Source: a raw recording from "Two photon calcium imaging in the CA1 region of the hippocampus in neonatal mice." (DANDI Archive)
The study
The authors image hippocampal CA1 in unanaesthetised, head-fixed mouse pups 5 to 12 days old, in most sessions while recording spontaneous movements. They ask how the activity of pyramidal cells and inhibitory interneurons relates to the pup's own movements, and whether this changes with age.

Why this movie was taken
It is one excerpt of one session among many, not chosen for its content, and may be uneventful. GAD-Cre pup, postnatal day 8, lower part of the pyramidal cell layer; no stimulus. One grey panel shows virally expressed GCaMP6s in pyramidal cells and interneurons (brighter when calcium rises). The tdTomato channel marking interneurons is not shown, so cell types cannot be told apart by label. 168 frames, about 0.36 s apart (3 raw frames averaged), 0 to 59.36 s; 1 µm per pixel (nominal). Motion-corrected by the authors, trimmed, lightly smoothed, fixed contrast; bleaching is uncorrected and movements can shift the focal plane. Recorded movements: tail twitch 7.7 s; left and right forelimb twitches 7.8 s; complex movements 17.6-26.0, 29.4, 37.0-38.1 and 50.5-59.4 s; left hindlimb 26.0-27.9 s; right hindlimb 40.9-42.2 s; left forelimb twitch 46.3 s.

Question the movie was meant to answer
Which cells change in brightness, when and where, and does this bear any relation in time to the recorded movements?

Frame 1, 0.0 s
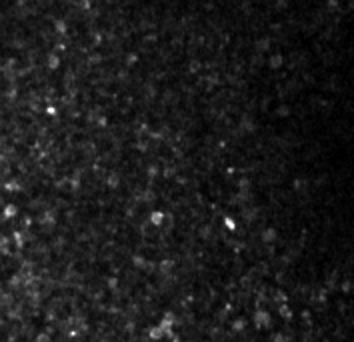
This is the lower pyramidal layer of CA1 in a postnatal day 8 pup, where pyramidal cells share the tissue with GABAergic interneurons. When a neuron fires, calcium enters through voltage-gated channels and GCaMP6s brightens; its slow decay stretches even a short burst over a second or more. In neonatal rats, twitches and startles are often followed by synchronous hippocampal bursts (early sharp waves), presumably because somatosensory feedback reaches CA1 through the entorhinal cortex; nerve stimulation evokes them after about 0.2 s, in roughly a third of trials (PMC10217913, PMC11082381). Around the end of the first week, local inhibition is also maturing and may begin to restrain these responses. The test here is whether cells brighten together after the recorded movements or independently of them.

The pup is between recorded movements, the first twitch being more than 7 s away. Most somata are barely above the neuropil, several as faint rings because GCaMP fills the cytoplasm and is largely excluded from the nucleus. A few cells, including a cluster at the lower edge, are brighter, and two compact spots are brightest of all. These could hold raised calcium or simply express more sensor, so one frame cannot show how active the network is; nor does brightness identify interneurons.

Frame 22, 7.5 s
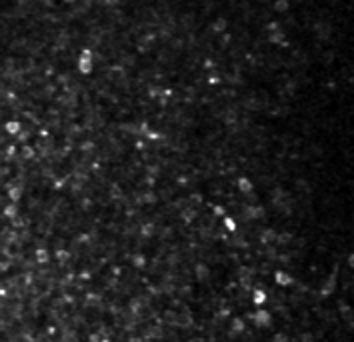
CA1 is already broadly active although the pup makes no recorded movement: in the first 4.5 s many somata, small spots (probably neurites cut in cross-section) and a few branched processes brighten in staggered order, mostly in the left half, while others fade. The central soma and lower-edge cluster seen at the start fade by about 1.4 to 2.5 s, as expected for decaying GCaMP6s transients; an upper soma flares at 1.8 to 2.1 s. Of the two brightest initial spots, one was gone by 1.4 s and so was transient; the other stays fixed and bright, suggesting high expression or sustained calcium, but it is too bright for the display to show small changes, so its constancy says little about focus.

Activity eases at about 5 s and then recovers. A lower soma flickers up at 4.3 s and climbs again from 6.4 s, and from 7.1 s a broader rise begins, with an adjacent pair toward the upper edge, several left-edge somata and the surrounding neuropil brightening together by 7.5 s. This precedes the 7.7 s tail twitch, so feedback from that twitch cannot have started it. Spontaneous network drive, or activity linked to preparing the movement, is more likely.

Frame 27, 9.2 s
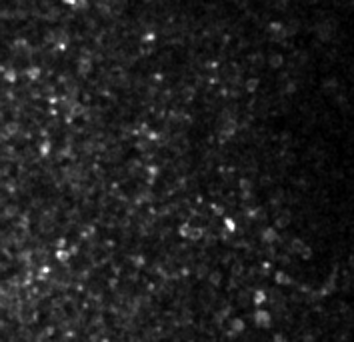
The population rise that began at about 7.1 s crests around the three twitches, tail at 7.7 s and both forelimbs at 7.8 s: neurons and neuropil are brightest across the field at 8.2 to 8.5 s, and the rise is already falling by 9.2 s. This is a loosely synchronous CA1 event spread over about 2 s, and it is the strongest so far. Its members still take turns. The adjacent upper pair and several left-edge somata were bright before the twitches and fade over the next second or so, as GCaMP6s would after firing stops. One soma on the left rises abruptly by 8.2 s and is declining by 9.2 s; a lower-left neighbour pair brightens one after the other; upper somata and spots join at about 8.5 to 9.2 s.

Because the rise began about half a second before the first twitch, feedback cannot be its origin, but it may have recruited the later cells and lifted the peak. Alternatively, a shared drive, perhaps from brainstem or entorhinal circuits, could have produced both the twitches and the CA1 event. The staggering argues against a single sharp volley. The tissue stays sharp, so a large focal shift is unlikely, but small ones could explain some faint rings appearing.

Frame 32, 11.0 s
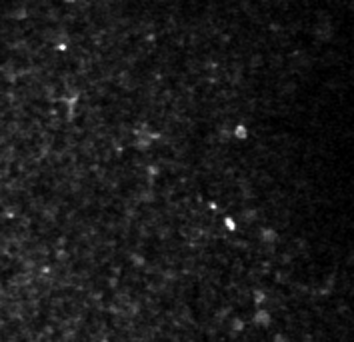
CA1's population event is over, and the network settles into a much quieter state 2 to 3 s after the twitches. From 9.2 to 11.0 s, the lower-left pair, several left-edge somata, the ringed pair left of the persistent bright spot and much of the surrounding neuropil dim together, gradually, as GCaMP6s would after firing stops. This shared decay confirms that many cells had been active in the same second or two. Inhibition or synaptic depression could help end such an event, but nothing here reports either.

A few elements run on their own schedule. A Y-shaped process on the upper left, probably a dendritic branch point, appears at 9.6 s and stays lit; two neighbouring upper spots peak around 10 s and fade. One soma right of centre rises at 10.7 s and is bright by 11.0 s, when a compact spot next to the persistent one also brightens. Both come over 3 s after the twitches, so spontaneous firing explains them better than direct feedback.

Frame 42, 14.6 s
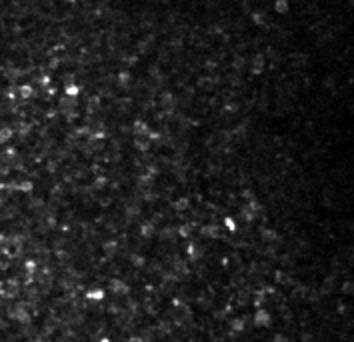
CA1 falls nearly silent and then starts a broad, loosely timed population rise without a recorded movement. By 12.8 s the right-of-centre soma and the Y-shaped process have faded, as GCaMP6s does once firing stops. Between 12.8 and 13.5 s many somata and small spots light up across the field, most strongly on the left, and recruitment continues to 14.6 s. The order is staggered: a left-edge spot, faintly lit since 11.7 s, is bright by 13.5 s; a left-of-centre soma is bright at 13.5 to 13.9 s and then fades; an intense upper-left spot and a lower-left one join by 14.6 s.

The last twitches were more than 5 s earlier and the next movement is 3 s away, so immediate sensory feedback is an unlikely trigger. Spontaneous drive, from recurrent CA3 or entorhinal input, is my guess. The tissue stays in register to within about half a micrometre and the lower-edge somata barely change, making a movement artefact an insufficient explanation, though some faint rings could reflect a small focal shift.

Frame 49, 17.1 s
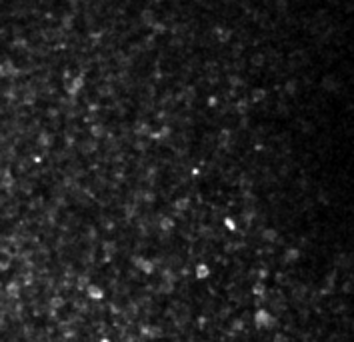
CA1 holds its broad activity for nearly 3 s, up to the first long movement at 17.6 s, but by continual turnover of cells and not by the same cells staying on. The upper-left group falls together: its ringed soma and small neighbouring spots are nearly gone by 15.6 s, while the intense spot beside them fades more slowly, to about 16.7 s. That difference probably reflects a larger calcium load or later firing in the brightest element.

Other cells keep replacing them. A central soma peaks around 15.3 to 15.6 s; an upper, right-of-centre soma peaks near 16.4 s; two compact spots, probably neurites, become bright by 16.7 s; and a lower central soma, faintly ringed at 16.7 s, is bright at 17.1 s. Overall activity scarcely changes meanwhile. All this precedes the recorded movement, so its sensory feedback cannot be the cause. Movement-preparatory drive is possible, but the rise began 4 s too early to be explained that way alone, and ongoing spontaneous turnover fits equally well. The lower-left bright spot's change toward a soma-like outline could include a slight focal shift.

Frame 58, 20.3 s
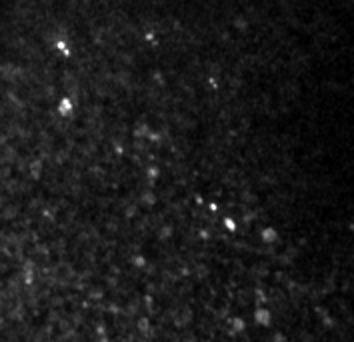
CA1 does not answer the start of the long movement at 17.6 s with a field-wide burst; instead the activity that preceded it collapses to about half within 0.7 s of onset and keeps falling, while a handful of elements brighten one after another. The two compact spots seen just before onset are gone by 17.8 s, and the lower central and lower-left somata fade by about 19.2 s, as GCaMP6s would after firing stops. An upper-left spot, faint at 17.8 s, and an upper central one are bright by 18.5 s; two spots beside the persistent one follow from 18.8 and 19.2 s. Between 19.2 and 19.9 s a soma-like upper-left profile appears abruptly.

These delays of 1 to 2 s permit movement-related input to a few cells, with inhibition perhaps quieting others, but they are long beside the 0.2 s of evoked hippocampal responses in neonatal rats (PMC10217913). The pup is still moving, and by 20.3 s the upper tissue is shifting, so the changing outlines of the new spots there would also fit displacement.

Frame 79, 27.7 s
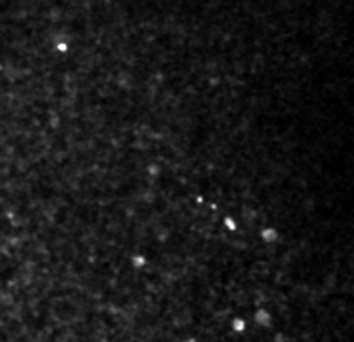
CA1 shows a modest, staggered wave of activity in the middle of the long movement, then falls quiet as movement continues in the left hindlimb. By 21.3 s, a lower-left-of-centre soma and several compact spots brighten; by 22.7 s, more spots surround the persistent one, and a ringed soma toward the lower right and one near the top edge light up. The ringed soma is faint by 24.2 s, while the spots beside the persistent one last to 25.2 s and mostly shrink away by 27.7 s, which suggests repeated firing in some elements and brief bursts in others. The lower-edge soma instead rises from about 23 s and stays bright, so the wave is no single volley.

Movement jolts the tissue itself from 20.6 to 22.4 s, by several micrometres in the upper half, where profiles double and streak; changes there cannot be read as calcium alone. The lower field moves less, and spots that stay lit for seconds after the jolts end are likelier to be active. Coming 3 to 5 s after onset, the wave could reflect feedback from movement within the bout, or spontaneous drive like the rise at 13 s. Hindlimb movement from 26.0 s brings no comparable recruitment.

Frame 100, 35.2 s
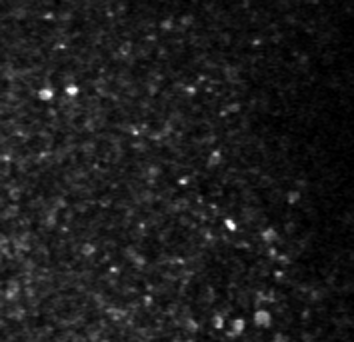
CA1 recruits a modest group of neurons around the brief 29.4 s movement, quietens, then starts another broad, staggered rise while no movement is recorded. The first group starts early: at 28.4 s, a second before the movement, small left-side elements and a beaded process, probably a dendrite, light up together. By 30.2 s a left-edge soma, an upper-left ringed soma and a lower-right cell are bright. They dim at 31.3 s and are nearly gone by 32.7 s, as expected for GCaMP6s after brief firing. The later cells' timing fits feedback from the movement, but the head start means ongoing activity contributed.

Spots near the persistent one brighten again by 31.3 s and the soma beyond it by 32.7 s, so activity there outlasts the left-side response. An upper-left soma rises from 33.1 s and is intense by 33.4 s, its neighbour flares at 34.8 s, and many fainter somata and spots appear across the field. This rise starts about 4 s after one movement and 4 s before the next, again favouring spontaneous drive. The tissue texture in the upper field also changes from 33.4 s, so a focal shift could reveal some faint profiles.

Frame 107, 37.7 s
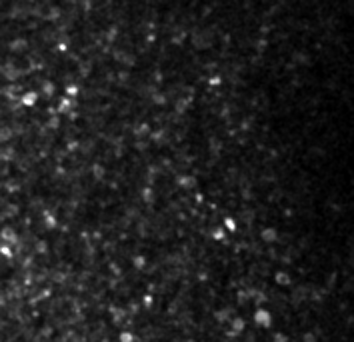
CA1 launches a field-wide population rise about 0.7 s before the pup moves again at 37.0 s. Until 35.9 s turnover is slow: of the intense upper-left pair, one soma dims from 35.2 s, as GCaMP6s would after firing stops, while its neighbour stays bright; a ringed soma left of centre appears abruptly at 35.5 s and a lower central spot is peaking by 36.3 s. Then between 35.9 and 36.6 s ringed somata, small spots and neuropil brighten together across the left and lower field, and the active area more than doubles. The tissue is still sharp and in register, so this is neither smear nor sensory feedback from the recorded movement; spontaneous or premotor drive, or a movement too slight to be scored, are the options.

From 37.0 s the tissue itself moves: profiles smear into slanted streaks, strongest in the upper half. By 37.7 s they are sharp again, overall activity is no longer rising, and an upper-left soma, a lower-left soma and a spot beside the persistent one are bright. Feedback could have recruited these, but a focal shift during the movement may have exchanged some profiles. The left-edge bright spot was already faintly lit at 36.3 s, so its rise began before movement.

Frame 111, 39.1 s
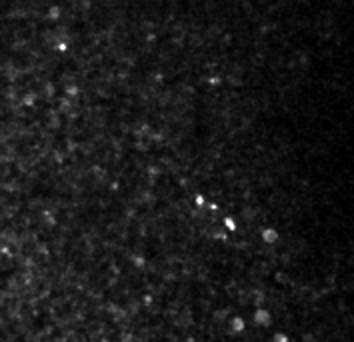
CA1's left-side population falls quiet as the 37.0 to 38.1 s movement ends, while a few cells near the persistent spot become active. Upper-left and lower-left somata, the left-edge spot and surrounding faint profiles dim together from 38.0 s and are weak by 39.1 s. This gradual fading in place is what GCaMP6s does after brief firing, so at least the brighter profiles at 37.7 s were probably active cells and not just a focal artefact. The upper-left spot stays bright, suggesting continued firing or a longer transient.

Two spots next to the persistent one brighten in turn, the farther by 38.4 s and the nearer by 38.7 s; the soma beyond brightens gradually, and a lower-edge cell peaks near 38.4 s. Spots there also rose 1 to 2 s after movement onsets at 17.6 and 29.4 s. That recurrence hints at delayed feedback to a local subset, or perhaps one beaded process, but movement-linked displacement remains possible.

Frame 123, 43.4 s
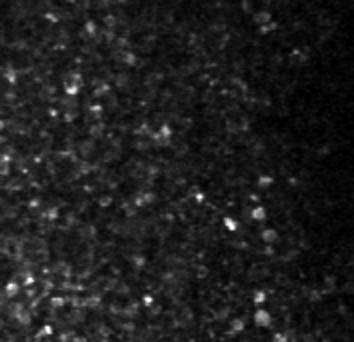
CA1 drops to a quiet state as deep as that at 12.4 s, then builds a broad, staggered population rise during and after the right hindlimb movement (40.9 to 42.2 s). By 40.5 s most profiles have sunk into the neuropil; the soma beyond the persistent spot has been brightening since about 39 s, before the movement, so its feedback cannot be the cause.

At 41.2 s, within half a second of onset, the first faint profiles rise across the field; at 41.6 s an upper-left soma is already intense and a few left and lower-left cells have joined. By 42.7 s ringed somata light up across the left, and by 43.4 s recruitment reaches cells around the soma beyond the persistent spot and near the lower edge. A start 0.3 to 0.7 s after movement onset from a silent baseline makes this the best candidate yet for sensory feedback, perhaps spread over the next 2 s by recurrent input. However, similar rises occurred without movement, and the left hindlimb evoked none. Stable lower-edge somata argue against focal shift alone.

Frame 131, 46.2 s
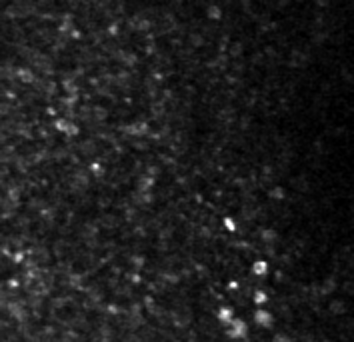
CA1's population rise around the right hindlimb movement dies away, and a new, broad rise starts before the 46.3 s left forelimb twitch. The old rise peaks at 43.7 s, when a ringed soma below the persistent spot brightens briefly. By 44.4 s most left-side cells are dimming, and by 45.1 s the field is nearly quiet, including the soma beyond the persistent spot, as expected once firing stops and GCaMP6s decays. Local inhibition may help end such waves, but these frames cannot show that.

The Y-shaped process first lit after the opening twitches is visible again by 45.1 to 45.5 s. Between 45.1 and 45.9 s a ringed soma toward the lower right brightens abruptly and a fading lower-edge soma recovers, suggesting renewed firing; a nearby compact spot, faintly lit since 44.4 s, intensifies too. By 45.9 to 46.2 s left-side elements are joining in number, and activity has risen about fourfold from its minimum. The rises at 45.9 s precede the twitch, so its feedback cannot explain them; shared spontaneous or premotor drive could. Most tissue stays in place, making displacement a weaker explanation here.

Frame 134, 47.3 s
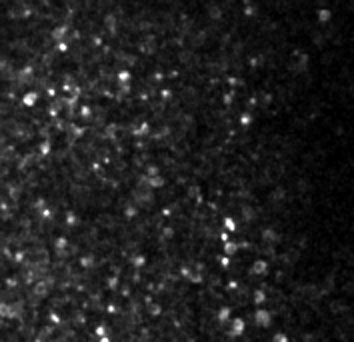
CA1's rise from 45.9 s accelerates across the left forelimb twitch at 46.3 s and crests at 46.9 s, its broadest recruitment so far. By 46.6 s an upper-left soma with an attached process is brightening; by 46.9 s a neighbouring ringed soma turns intense; and by 47.3 s an upper-left spot and other spots and somata across the field have joined, including several right of centre. Two spots below the persistent one appear in sequence. As around the opening twitches, CA1 was already climbing before the pup moved and peaked about half a second after. Twitch feedback could have amplified the rise, which would suit the speed-up, but could not have started it; a shared upstream drive is the alternative.

Calcium is probably not the whole story. A left-side soma pair still clear at 46.6 s is lost by 46.9 s, fast for GCaMP6s decay, while the upper tissue is streaked at 46.6 s and lower-edge outlines change. Most of the field stays in register to within about a micrometre, however, so displacement can alter individual profiles but not produce the whole rise. The Y-shaped process stays lit, as it has since before the twitch.

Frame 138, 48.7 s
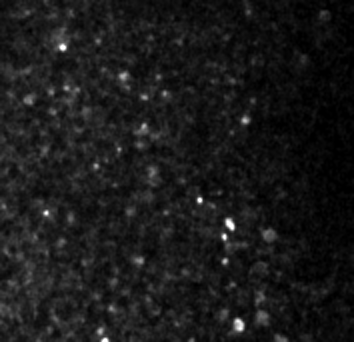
CA1's broad recruitment around the left forelimb twitch dies away within about 2.5 s of the twitch, while the pup makes no recorded movement. From 47.3 to 48.7 s most left-side somata and small spots dim together in place. A soma with an attached process is already weak by 48.0 s, whereas the ringed soma near the left edge fades more slowly, as GCaMP6s would if the cells had fired at different times or carried different calcium loads. The Y-shaped process declines in step with its neighbours, which suits calcium in a dendrite better than a change of depth, though tissue slowly settling back could contribute.

A few elements escape the decline. The intense upper-left spot and a lower-edge soma remain bright, a soma right of the persistent spot brightens gradually, and a compact spot on its left intensifies abruptly between 48.3 and 48.7 s. These late rises, about 2 s after the twitch and before the next movement at 50.5 s, probably reflect ongoing spontaneous firing rather than direct feedback.

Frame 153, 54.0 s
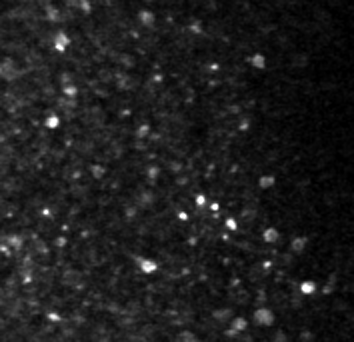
CA1 falls quiet again before the long movement begins at 50.5 s, then produces two broad, staggered rises within its first 3.5 s. The soma right of the persistent spot keeps brightening through 50.5 s, so that rise began before the movement. The upper tissue blurs and shifts at 50.5 to 50.8 s. At 51.2 s a lower central spot, a spot beside the persistent one and faint rings join; by 51.5 s recruitment is general, and it crests at 51.9 s with left-side cells and several spots around the persistent one bright and an upper-right soma reaching its peak by 52.3 to 52.6 s. Unlike the rises around the twitches, this one follows movement onset, by about 0.7 to 1 s, which suits sensory feedback recruiting the network, though similar rises occurred without movement.

Activity sinks to less than half by 53.0 s, partly because tissue motion streaks the field at 53.0 to 53.3 s, and by 54.0 s a partly different set is bright: an upper-left soma, a lower central soma with a process, and several right-side somata, one intense. Their abrupt appearance after the streaking could mix firing with a changed focal plane. The upper-right soma dims in place across that motion, as a GCaMP6s transient would, so its firing is the more secure.

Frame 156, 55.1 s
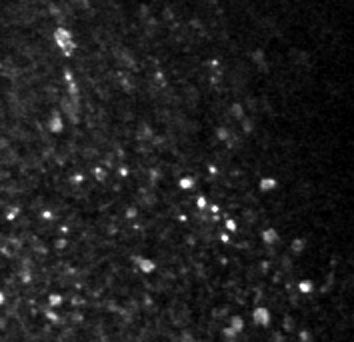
CA1 keeps recruiting new elements about 4 s into the long movement while others decay, so this looks like prolonged, staggered turnover and not a single volley at movement onset. An upper-left soma intensifies by 54.4 s, a spot below it climbs through 54.7 s, and a left-of-centre spot brightens at 54.4 s. The right-side soma level with that spot and a small spot in the persistent cluster rise more gradually, while a soma just above the cluster is faint at 54.7 s and intense by 55.1 s. The upper-right soma continues to dim and the lower central one weakens. The lower central and lower-right somata remain in place, which supports real firing as part of what appeared at 54.0 s.

Ongoing feedback from the moving body could sustain this recruitment, as could recurrent drive. At 55.1 s tissue motion streaks and splits the upper-left profiles, so their sudden change, and probably some new spots, cannot be read as calcium alone.

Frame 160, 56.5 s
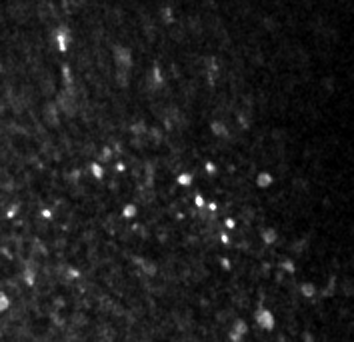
CA1 is now losing more active cells than it gains, about 5 to 6 s into the long movement, so continued body movement is not holding the whole recruited group active. The lower central soma, the lower-left pair and a left-side soma dim stepwise in place. The intense lower-right cell fades to a faint ring by 56.5 s, as GCaMP6s would when firing stops and calcium is cleared.

A few neurons still join: a left-of-centre soma, only a faint ring at 55.8 s, brightens sharply by 56.2 s and stays bright, while small elements below the persistent cluster and at the lower left rise more modestly. Fresh feedback within the bout or recurrent drive could recruit them. The soma just above the cluster remains intense throughout, making its rise at 55.1 s more likely real firing than a momentary shift. The upper-left soma dims beside a brightening spot, but tissue motion stretches the upper profiles again by 56.5 s, so their exchange is uncertain.

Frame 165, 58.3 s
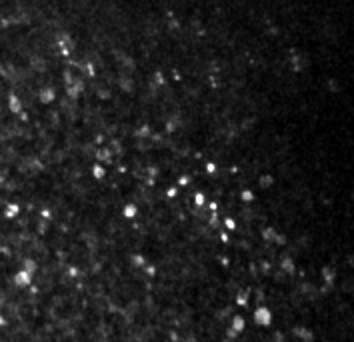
CA1 exchanges much of its visible active population 7 to 8 s into the long movement, probably through both new firing and a change in the depth being imaged. Until 57.2 s most bright cells hold or dim gently. After the upper tissue streaks and shifts by several micrometres at 57.2 to 57.9 s, a compact spot left of the persistent cluster, a soma to its right and a lower-left soma are all bright by 57.9 s, and upper-left somata sharpen by 58.3 s. Renewed sensory feedback or recurrent input could recruit them together, but such simultaneous appearance right after motion cannot establish a volley.

The soma just above the cluster shrinks and dims step by step from 57.2 s onward, across the motion and after it, as a GCaMP6s transient would, which supports real firing behind its rise at 55.1 s. The right-side soma is less secure: it drops from clear to faint within the streaked frames, while another soma appears close by, so a depth change probably hides part of it. The left-of-centre soma dips and brightens again by 58.3 s, which could be renewed firing, though motion could contribute to that dip.

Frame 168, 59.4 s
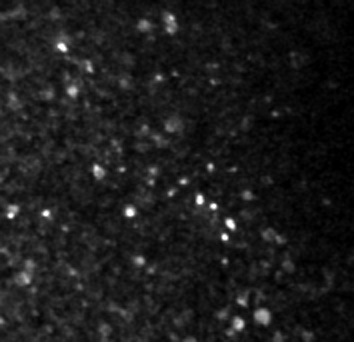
CA1 ends the excerpt still exchanging active cells, 8 to 9 s into the long movement. The soma right of the persistent cluster, the lower-left soma, a left-edge soma and the spots above and left of the cluster dim stepwise in place from 58.3 to 59.4 s, as GCaMP6s would after firing stops. This gradual loss makes firing a likelier part of their appearance at 57.9 s than I allowed, though it cannot rule out tissue drift. The left-of-centre soma and lower-edge cells stay bright.

Meanwhile, an upper-left soma brightens by 59.0 s, and an upper central pair climbs steadily from 58.6 s, suggesting fresh firing. Their neighbour appears only at 59.4 s, so a focal change remains possible there.

Overall, the largest rises cluster around movements, but those at 7.7, 37.0 and 46.3 s began before the recorded onset; only those after 40.9 and 50.5 s started from quiet once the pup moved, and others occurred without movement. Sensory feedback may therefore amplify an ongoing, spontaneously active network, or movement and CA1 may share a driver, but one minute cannot establish either.

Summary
In CA1 at postnatal day 8, individual neurons fire in turn, and their turnover swells into loosely timed population rises lasting a few seconds, separated by near silence. Each GCaMP6s transient probably reports a short burst whose calcium is cleared over a second or more. Activity was already broad in the first 4.5 s, eased at 5 s, climbed from 7.1 s and crested at 8.2 s, around the 7.7 to 7.8 s twitches, then fell to near silence by 12.4 s. A broad rise from 13 s to 17.4 s came without movement and collapsed when the long movement began. Modest rises followed at 22 s within that movement, around 29.4 s, and at 33 to 35 s during rest. Activity then more than doubled at 36 to 36.6 s, just before the 37.0 s movement. After a silent 40.5 s, recruitment spread from 41.2 to 43.7 s around the right hindlimb movement and ended by 45.1 s. The broadest rise began by 45.9 s and peaked at 46.9 s, around the 46.3 s twitch. The last movement brought rises at 51.9 s and from 54 s, with active elements exchanged until the end. Sensory feedback, recurrent CA3 or entorhinal input and inhibition could shape this pattern, but the movie does not separate them. Tissue motion contributed to some changes, notably at 20.6 to 22.4, 37, 46.6, 50.8, 53 and 55 to 58 s.

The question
The movie answers which elements change, and when, fairly well; it answers their relation to movement only partly. Left-side somata, spots around the persistent one and lower-edge cells brighten at different times, without a sharp field-wide volley. The three highest crests before the last movement fall within about half a second of the 7.7, 37.0 and 46.3 s onsets, but in each case the rise began 0.4 to 0.7 s earlier, so feedback from the recorded movement cannot have started it. The rises at 41.2 and 51.2 s do follow onset, by 0.3 to 0.7 s, from a quiet baseline. Against a fixed link, broad activity in the first 4.5 s, at 13 to 17 s and at 33 to 35 s lacks a recorded trigger, activity fell at the 17.6 s onset, and left hindlimb movement evoked little. Over the seven movement onsets, the average rise was not clearly beyond chance: shifting the activity in time matched it about one time in eleven. In two other pups of this dataset (postnatal days 7 and 8), CA1 also tended to peak within about 1.5 s after twitches, and several of those rises likewise began before the twitch. Focal shifts, few events and unlabelled cell types prevent a firm conclusion.

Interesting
1. The persistent spot gains bright neighbours: the row is nearly absent at 17.1 s, partial at 39.1 and 48.7 s, and extended at 59.4 s. The same spots brighten 1 to 2 s after several movement onsets (17.6, 29.4, 37.0 s). It could be one beaded process or several coactive neurites. Confidence is moderate that the elements recur, low that they belong together. A z-stack with tdTomato, faster imaging and trace correlations would test this.

2. The rises around 7.7, 37.0 and 46.3 s begin before the recorded movement and peak at it or just after. A brainstem or entorhinal drive shared by body and hippocampus could do this, as could a slighter movement that was not scored, with feedback adding to the peak. Confidence is high that activity leads in this clip, low in the cause. Muscle recordings with frame-accurate timing, more events, and blocking limb feedback would separate them.

3. Several broad rises end in field-wide quiet (12.4, 28.1, 40.5, 45.1, 50.1 s), even though the left hindlimb kept moving until 27.9 s. Inhibition or synaptic depression might limit each wave. Confidence is moderate in the pattern, low in the mechanism. Longer recordings with hippocampal field potentials, plus reversible interneuron silencing, would test it.

